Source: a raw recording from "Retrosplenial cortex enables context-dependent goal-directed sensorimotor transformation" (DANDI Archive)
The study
Thirsty head-fixed mice learn to lick for water within 1 s of a brief whisker deflection, but only during one of two background noises; licking after a tone is always rewarded. The authors image dorsal cortex and aim a blue laser at cortical sites to ask how context changes activity flow from sensation to movement.

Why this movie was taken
It is one of many sessions, here a control: awake mouse PB195, marker tdTomato (line inferred), calcium-insensitive and probably without ChR2. Brightness changes reflect blood, movement or stray light. One widefield dF/F panel shows left cortex through the skull: anterior right, lateral up, midline at bottom; top right corner is outside the brain. Pixels 27.8 µm; single cells unresolved. Four 5 s trials in pink noise (whisker rewarded) are joined, so the picture jumps at 5, 10 and 15 s. Frames are 0.1 s apart (5 averaged), smoothed, baseline-subtracted, without haemodynamic, motion or bleaching correction. Positions are x from left, y from top. Trials: 1 s, no stimulus, no lick, laser at 16%, 17%; 6 s, whisker, lick about 7.0 s, water, laser at 16%, 89%; 11 s, whisker, lick about 12.1 s, water, laser at 16%, 17%; 16 s, no stimulus, no lick, laser just off the left edge. Each laser lasts 1 s.

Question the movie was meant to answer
Without a calcium sensor, does the signal change around laser, whisker deflection or licking, and if so where and when?

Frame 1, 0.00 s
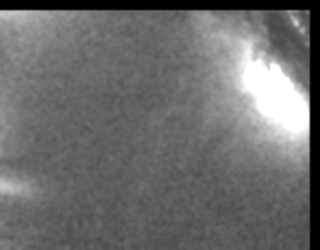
The left dorsal cortex of an awake, thirsty mouse is seen through the skull, with somatosensory areas lying behind the frontal motor areas. In other work, a whisker deflection reaches barrel cortex through brainstem and thalamus within tens of milliseconds, then spreads to secondary somatosensory and motor cortex, where licking is prepared; context can decide whether that happens. Here the cells carry tdTomato, which does not follow calcium, so spiking cannot directly brighten them. Active neurons could still alter the signal through blood: arterioles usually dilate over about a second, and haemoglobin absorbs light. Licking and chewing also move the brain against the skull in other work (PMC12119086). The session therefore tests what laser, whisker and lick do to the signal without a calcium report.

At this moment the mouse is in pink noise, a second before the first laser, with no whisker stimulus or lick due in this trial. Most of the cortex is even, with no discrete active area. The saturated patch along the anterolateral brain border and the weaker glows at the posterior edge precede the scheduled laser. Each pixel is measured against its own low level over the whole clip, so a patch that reads bright now may simply mark tissue whose signal falls at other times, rather than extra light or local blood change at rest.

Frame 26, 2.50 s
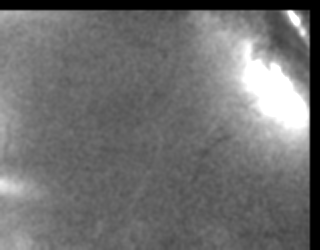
The cortex passes through its first laser pulse without a visible local response. Over the lateral posterior target, tissue stays at the level of its surroundings during the pulse (1 to 2 s) and half a second after it, with no bright spot, dark spot or spread toward motor areas. This fits cells whose tdTomato does not report spiking and which probably lack ChR2, and it argues against strong laser leakage. A slower blood response could still follow.

What changes is elsewhere. The posterior-edge glow fades before the pulse, by 0.8 s, then recovers and is brighter by 2.5 s, spreading along that edge. Since the fading precedes the laser, spontaneous movement or blood-volume drift is likelier than a laser effect, though the late brightening alone cannot exclude one. A thin, dark, vessel-like line behind the anterior patch appears at 0.8 s, is lost during the pulse, and returns by 2.1 s. It is probably a surface vessel shifting slightly or changing calibre.

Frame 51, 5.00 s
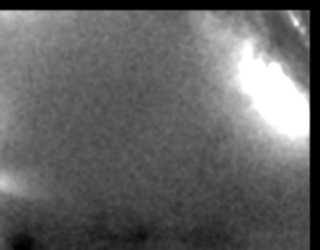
The cortex shows no delayed blood response at the first laser target: lateral posterior tissue stays level with its surroundings to 4.6 s, well over two seconds after the pulse. Evoked blood-volume changes usually appear within that time in other work, so the pulse probably drove little local activity, as expected without ChR2.

The midline changes instead. Its posterior tissue loses its glow between 2.5 and 2.9 s, while a dark strip briefly borders the remaining posterior glow and a dark vessel behind the anterolateral border stands out at 2.8 s. That fast change suggests tissue and vessels shifting during spontaneous movement. The posterior midline then swings up and down several times, by one or two per cent, partly brightening near 3.6 s and 4.4 s and dipping at 4.0 s and 4.6 s. Reversals within half a second fit small brain movements, perhaps with breathing or posture, better than a steady filling of the sagittal sinus, although pressure changes could also move venous blood that quickly.

The midline patches at 5.0 s fall at the join with the next trial, so their difference from the last frames of this one cannot be read as continuous physiology.

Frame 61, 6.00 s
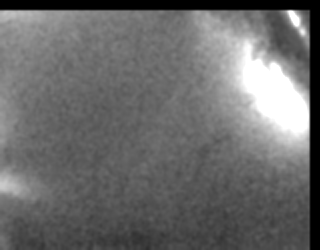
The cortex is waiting in pink noise before its second trial's stimulus, and its midline signal still swings without any whisker, laser or lick. Dark patches along the midline, deepest at its posterior end, persist to 5.2 s, fade by 5.5 s, return between 5.7 and 5.8 s and have largely gone again at 6.0 s. These are the quick reversals seen at the midline in the first trial. Small brain movements, perhaps tied to breathing or posture, probably shift the sinus and its bordering tissue; pulsation of venous blood remains possible.

Whisker and laser onset fall at 6.0 s, too early to judge a response. Barrel and motor areas show no discrete spot, and the medial laser target shows no focal glow. The posterior midline's recovery there repeats one seen before the stimulus, so timing alone cannot make it evoked. The streak that brightens at 6.0 s lies outside the brain and probably reflects stray light or movement.

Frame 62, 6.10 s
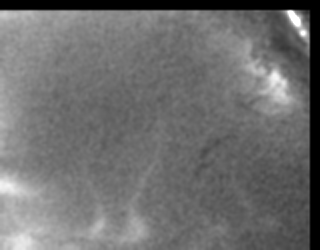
The brain probably shifts beneath the skull 0.1 to 0.2 s after whisker and laser onset, as the mouse reacts to the stimulus. The signal tips like a seesaw: within 0.1 s the saturated anterolateral border patch shrinks to a ragged remnant, falling by more than 3%, while midline tissue rises by up to about 5% toward its posterior end and central cortex hardly changes. A thin bright line, probably a vein draining toward the sagittal sinus, now runs laterally from one midline patch, and the dark vessel behind the anterior patch becomes clearer.

Opposite changes at two borders, with vessels outlined bright and dark, fit displacement. Arterioles normally take several hundred milliseconds to dilate, so neurovascular coupling is too slow, although a sudden pressure change could empty veins mechanically. The medial laser target lies within the broad glow, but the brightest patches flank it, arguing against a simple light spot.

Barrel cortex shows no discrete response. The first lick is still about 0.9 s away, so tongue contact with the spout cannot be the cause. In another recording of this mouse the same shift follows a whisker deflection without any laser, and is absent after a deflection it does not answer, so movement that leads to the lick is likelier than a laser effect.

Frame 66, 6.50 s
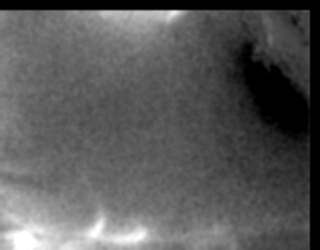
The mouse probably keeps moving after whisker and laser onset, so the brain and its borders carry the signal. At the anterolateral border, the bright remnant almost vanishes by 6.2 s and reverses to deep darkness by 6.3 s; the dark area shrinks at 6.4 s, then enlarges. Such reversals within 0.1 s are too fast for arteriole dilation and do not follow a steady laser. Tissue shifting across a steep brightness edge, or face muscles and skin altering stray light, fit better.

The other borders change too: the lateral edge brightens from 6.3 s, while the midline patches sharpen into a connected arc, probably outlining the sinus and joining veins. The lateral vein line and the anterior dark vessel fade, which favours displacement over lasting vessel filling.

Barrel cortex still shows no discrete response, and no spot centres on the medial laser target. The lick is 0.5 s away. In other work, trained mice begin to move the tongue and jaw after a whisker stimulus and before they lick, but only in trials they answer (PMC8285666), so this is probably such an anticipatory movement, with whisking as another candidate.

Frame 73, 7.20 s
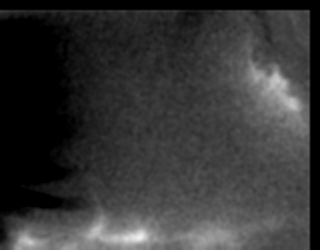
The mouse's first lick probably moves the head tissues and brain: the border pattern flips at about lick time, after half a second of relative stability. From 6.5 to 7.0 s the anterolateral darkness enlarges and then holds, while the lateral glow beside it slowly fades. By 7.1 s both have nearly vanished, and by 7.2 s the anterolateral border is bright while posterior cortex is deeply dark. The drop is graded, about 5% at the posterior edge and close to nothing in the most anterior medial cortex, and takes 0.2 s. Tongue and jaw muscles act this quickly, whereas blood-volume responses normally build more slowly. The tapering dark bands near the posterior midline probably follow veins, so a rapid mechanical change in their filling could contribute.

The laser also ends at about 7.0 s. Loss of stray light could dim the posterior midline, but would not readily brighten the anterolateral border, and the dimming spreads far beyond the medial laser target. The midline arc outlasts the laser, favouring displaced tissue there. Barrel cortex falls by about 1% with its surroundings and shows no discrete response.

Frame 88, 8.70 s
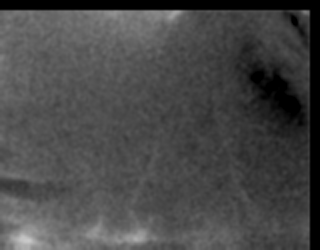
The mouse probably keeps moving as it drinks its reward, though only the first lick is timed, and the border swings back and forth every few tenths of a second. The anterolateral border saturates at 7.4 s, is deeply dark at 7.7 s, almost level at 7.9 s, dark at 8.0 s, faint at 8.1 s, dark again at 8.2 to 8.3 s, bright at 8.4 to 8.5 s and dark by 8.7 s. In its deepest dark phases the lateral edge glows, the same pairing seen before the lick. The laser is now off, so it cannot drive these reversals; tissue displacement or moving facial tissue fits better, and repeated jaw strokes, blurred by 0.1 s frames, are a likely source.

Posterior cortex swings as well: it loses much of its darkness at 7.6 s, is dark again at 7.8 to 7.9 s and at 8.1 to 8.3 s, then ends brighter than before. Cortex as a whole stays about 1% below its level before the lick until about 8.4 s. Its fast onset was mechanical, but extra blood may help to hold it down. A focal blood response in barrel cortex is not evident 2.7 s after whisker onset. The dark posterior band persists but fades, and a thin curved line in anterior cortex is clearest at 8.0 s. Both are probably vessels shifting, though slower changes in venous filling may contribute.

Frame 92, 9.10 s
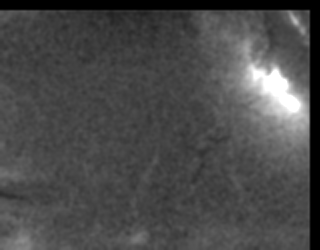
The mouse probably makes another movement about 2 s after its first timed lick, perhaps while still drinking, and the brain swings back to its other position. The anterolateral border is darkest at 8.8 s, breaks up by 8.9 s, turns faintly bright at 9.0 s and saturates at 9.1 s, while the lateral glow and most midline glow fade. The laser has been off for two seconds, and arterioles could not reverse the border this fast. The bright patch keeps much of the dark patch's lobed outline, so moving face or skin may be changing stray light on a fixed structure, as well as shifting tissue.

Inside the cortex, a fine dark branching vessel emerges behind the anterior patch by 9.0 s, while thin pale lines persist nearby, which favours some real displacement. The posterior dark band deepens, fades and narrows unevenly, as a shifting vein might. Barrel cortex dims slightly with its surroundings, so a small, broad blood increase is possible but no focal response stands out.

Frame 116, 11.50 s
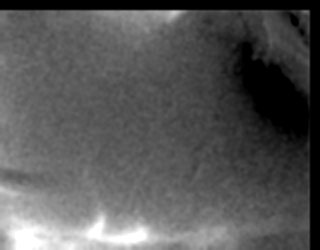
The mouse probably makes the same movement after a second whisker deflection, which points to movement that leads to the lick rather than to the laser. First it goes quiet again: from 9.2 s, about two seconds after its timed lick, the anterolateral border stays saturated to the end of that trial and from the join at 10 s until the next stimulus. The midline darkens briefly at 10.5 to 10.6 s, before any stimulus. Whisker and laser start at 11.0 s; at 11.1 s the patch has shrunk and the midline brightens, and by 11.5 s the border is deeply dark, the lateral edge glows and the midline arc is sharp, as at 6.5 s.

The laser is now at the first trial's lateral target, where the pulse alone produced no such reversal, yet the midline glows as strongly as when the laser was aimed there. In other recordings of this mouse, the shift follows whisker deflections with the laser elsewhere or off, and two laser pulses without a whisker do not cause it. The lick is still 0.6 s away.

The vessel behind the anterior patch, dark at 11.1 s, is replaced by a thin bright line, as expected if it shifts. Barrel cortex and the laser target show no focal change.

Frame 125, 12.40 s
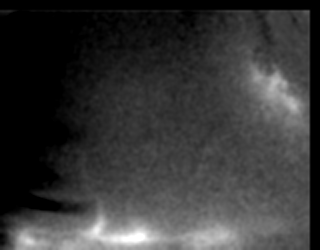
The mouse's lick probably drives the second border reversal, much as in the previous trial. The anterolateral darkness enlarges by 11.8 s and persists through laser offset at 12.0 s and the lick near 12.1 s; between 12.2 and 12.4 s it turns bright and the lateral glow disappears. Because the dark state outlasts the laser, simple loss of laser light cannot explain the flip, so tongue, jaw or facial movement fits better.

Cortex also dims broadly from about 12.0 s, just before the spout is touched, and central cortex falls by about 1.5% in 0.4 s. The mouth must open before the tongue arrives, so the same movement can explain an early start; a blood response would build more slowly, though it could help to keep the cortex dim afterwards. Posterolateral darkness appears by 11.8 s and deepens abruptly after the lick. It includes the laser target, but a similar change followed the medial pulse and none followed the first pulse here. Barrel cortex shows no separate response.

The posterior dark band shifts toward the midline while the midline arc stays in place; this weakens my earlier idea of one vein moving with a displaced brain and favours changing shadows or venous filling.

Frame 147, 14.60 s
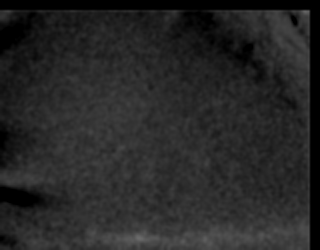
The mouse probably keeps moving while drinking, and its border signal does not return to the bright resting level. The anterolateral border goes from bright to patchy dark by 12.8 s, thins at 13.0 s, forms a broad dark band from 13.1 s that is widest around 13.5 s, shrinks to a remnant by 14.2 s, darkens broadly once more at 14.3 to 14.4 s and is reduced to a thin line by 14.6 s. The lateral glow rises and fades with the main dark phase, as after the first reward, again without the laser. This lasts longer than after the first lick, when the border was bright again two seconds later.

Posterolateral cortex stays dark until 13.9 s, largely recovers by 14.2 s, then dips again with the border at 14.4 s. Its duration allows a blood-volume contribution, but moving in step with the border suggests a shared change in posture or stray light. The midline arc outlasts the main dark phase and collapses by 14.5 s, so the sinus region probably follows a partly separate movement.

Different thin vessel-like lines appear in anterior and central cortex at 12.8 and 14.2 s, the first pale with a dark flank, supporting some real brain displacement. Barrel cortex shows no focal response up to 3.6 s after whisker onset.

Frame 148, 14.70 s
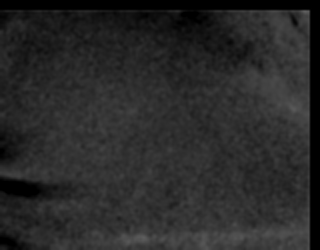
The mouse probably makes one more small movement, 2.6 s after its lick and 2.7 s after the laser. Within 0.1 s the thin dark line along the anterolateral border gives way, over its anterior part, to a weak glow, while its lateral part stays dark and softens. This is the usual dark-to-bright swing, but much weaker, and too fast for arteriole dilation.

The posterolateral corner loses its darkness in the same step, which favours a shared shift of tissue or stray light over draining blood. The posterior dark band and its pale lateral rim move slightly laterally, while the faint midline glow stays put. As after the lick, that mismatch argues against the whole brain sliding as one; a moving shadow or changing venous filling fits better.

Barrel cortex and the laser target show no focal change.

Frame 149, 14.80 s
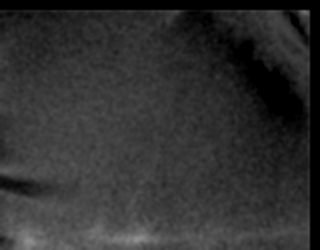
The mouse probably makes a larger movement 2.7 s after its timed lick, so its tissues are still swinging. Within 0.1 s the weak anterolateral glow reverses to a broad, deeply dark band along the brain border, while pale and dark streaks sharpen outside the brain. Arterioles could not produce this so quickly. Change on both sides of the border suits moving face or skin altering stray light, perhaps with brain displacement.

The same dark border followed both whisker onsets. Here it forms 3.8 s after the whisker and 2.8 s after laser offset, so it needs neither and probably marks a common facial or licking movement; later licks are untimed.

The midline brightens in the same step, suggesting it is coupled to the border this time, while the posterior dark band thins and fades. Barrel cortex lightens slightly with its surroundings, without a focal response.

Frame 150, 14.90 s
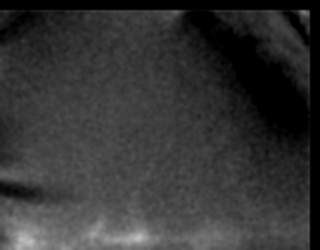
The mouse probably carries the movement begun at 14.8 s further in the same direction, so it probably lasts longer than one tongue stroke. Head-fixed mice lick about four to nine times a second in other work (PMC11870073), yet the anterolateral darkness has now built over two 0.1 s steps, widening into neighbouring frontal cortex and along the border. That favours a sustained facial or postural shift, or a whole lick bout, although 0.1 s sampling cannot resolve single licks.

The midline patches brighten again and a broad glow appears toward the anterior midline, supporting coupling with the border. Their outlines barely move, whereas the posterior dark band shifts toward the midline, reversing its drift at 14.7 s. One rigid brain slide would not do this; a moving shadow or local tissue deformation is likelier, and 0.1 s is short for venous refilling.

The posterolateral corner gains a dark oblique streak, probably another border effect. Barrel cortex shows no focal change.

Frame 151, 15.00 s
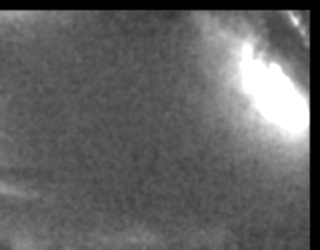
The mouse is now in its fourth trial, so the border's leap from deep darkness to saturation is a join between recordings, not a movement completed in 0.1 s. How the movement of 14.8 to 14.9 s ended is unknown.

The anterolateral border is bright a second before the laser, with no whisker or lick due, as it was before the stimulus in all three earlier trials. The bright state is therefore the resting level of a mouse that is waiting, and the dark state is the departure: here each pixel has one zero for the whole clip, so a border that spends about a quarter of it dark reads bright at rest. Movement is needed to explain the darkness, not the brightness. Central cortex is also back near its usual waiting level.

A thin pale line lies almost where the posterior dark band was. Its return there weakens my moving-shadow idea and favours a fixed structure, probably a vessel, whose contrast reverses with small displacements or changes in filling. Barrel cortex is even, with no focal signal.

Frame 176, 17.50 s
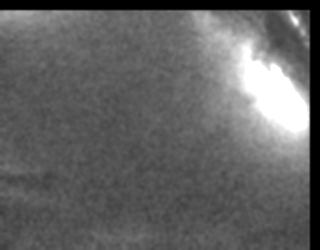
The mouse probably keeps its face fairly still through this laser-only trial, because the anterolateral border stays saturated from before the pulse to half a second after it. It does make one small movement: the border patch shrinks by about two fifths at 15.9 to 16.0 s and the midline brightens at 16.0 s, a faint version of the seesaw after whisker onset, but it begins before the laser and is reversed by 16.2 s. Two trials with laser but no whisker or lick now lack the full bright-to-dark reversal, which favours movement leading to a lick over the laser, though four trials are few.

Cortex then dims while the laser is on. The midline swings, dark at 16.2 s, recovered at 16.3 to 16.5 s and darkest at 16.6 s, while central and barrel cortex slip by about 0.5% until 16.8 s; all are back by about 17.1 s. The loss is steepest at the posterior midline and almost absent laterally. Laser leakage should add light, and in this mouse's other recordings two pulses at the same site are accompanied by slight brightening, so small movement, perhaps with venous filling, is likelier.

The posterior streak fades at 16.1 s and returns by 16.3 s. Dark vessel-like lines run laterally from the midline around 16.6 s, as shifted or fuller draining veins might. Barrel cortex shows no focal response.

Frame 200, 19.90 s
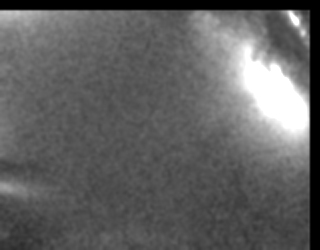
The cortex probably tips once more, and its draining veins may fill, for about a second without task input. Medial and central cortex lose signal from 18.2 s, are darkest at 18.6 to 18.7 s toward the posterior midline, ease at 19.1 s and are near their earlier level by 19.5 s. The first step, about 0.5% in central cortex, takes only 0.1 s, and the lateral edge of cortex brightens slightly while the midline falls by 2 to 4%. Both suit movement; a general rise in blood volume would dim lateral cortex too. Two thin dark vessel-like lines running from the midline are clearest near the peak, as haemoglobin in fuller veins or a small shift would allow. The pattern repeats the dimming at 16.6 s, so it needs no laser. The anterolateral border stays saturated, so this is not the full facial or licking pattern.

The posterior streak turns dark at 18.2 s and pale by 18.5 s in the same place, and outlasts the dimming, with a dark line lateral to it by 19.9 s, probably a shifted vessel.

Barrel cortex again shows no focal response. Across these four trials, the strongest changes sit at the borders and midline and resemble movement more than local activity.

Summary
In other work, whisker touch excites barrel cortex within tens of milliseconds, then activity reaches motor areas that prepare licking. In this mouse tdTomato does not report spiking, so the signal follows blood, movement and stray light.

While the mouse waited, the anterolateral border kept a steady bright level (0.0 to 6.0, 9.2 to 11.0 and 15.0 to 19.9 s). The lateral posterior laser pulse (1 to 2 s) produced no local response. Between 0.1 and 0.2 s after whisker and laser onset at 6 s the border fell and the midline rose together (6.1 s); the border was deeply dark by 6.3 s and became bright again around the lick (7.1 to 7.2 s). The second whisker trial repeated this: dark by 11.5 s, bright at 12.3 to 12.4 s, after the lick. Further swings while the mouse was probably drinking, every few tenths of a second, needed no laser or new whisker stimulus (7.4 to 9.1, 12.8 to 14.9 s). Facial, jaw or postural movement that shifts the brain is the likeliest cause. In the last trial the border stayed bright, while medial and central cortex dimmed twice, around 16.6 and 18.7 s.

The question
Yes, the signal changes without a calcium sensor, mainly at the borders. After both whisker onsets the anterolateral border swings from bright to dark and the midline brightens (6.1, 6.3, 11.5 s). Around both licks the border flips back and cortex dims, from about 5% at the posterior edge to little in anterior medial cortex (7.2, 12.3 s). Barrel cortex stays within about 0.1 to 0.2% of its surroundings. This agrees with tdTomato controls in a related task, where the whisker evoked no clear response but midline and frontal areas showed positive signals (PMC8285666). The laser gives no focal spot, and both laser-only trials lack the border reversal, although a medial dimming overlaps the last pulse.

In this movie both whisker stimuli came with a laser. In two other recordings of this mouse, the shift follows whisker deflections with the laser elsewhere or off, and not two laser pulses alone or one whisker deflection the mouse did not answer. That favours movement leading to the lick. In another control mouse, border dips also occur in trials without whisker or lick, so the movement can be spontaneous. Few trials, clipped border values and uncorrected blood and motion limit this; small responses could be missed without trial averaging.

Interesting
1. The border has a bright resting level and a dark state that begins 0.1 to 0.2 s after the whisker, 0.9 to 1.0 s before the first lick, and returns during probable drinking. It may report facial posture or preparation to lick. Moderately sure of a movement origin, less sure of preparation, although an unanswered whisker deflection in another recording lacked it. Test with synchronised face and jaw video, comparing answered and unanswered whisker trials without laser.

2. Medial and central cortex dim from 18.2 to 19.1 s, as more briefly at 16.6 s, while the lateral edge does not and the border stays bright. Dark lines that look like draining veins appear at both times. This could be a small tilt of the brain, venous filling, or both. Low to moderate confidence. Test with green reflectance near 530 nm, where haemoglobin absorbs, alongside motion tracking and breathing.

3. The posterior streak is pale at 0.0 and 6.1 s, dark at 14.8 s, dark at 18.2 s and pale again by 18.5 s in nearly the same place. It may be a vessel whose contrast reverses as it shifts or fills. Low to moderate confidence. Test by matching raw frames to a vessel map and tracking displacement and vessel width.

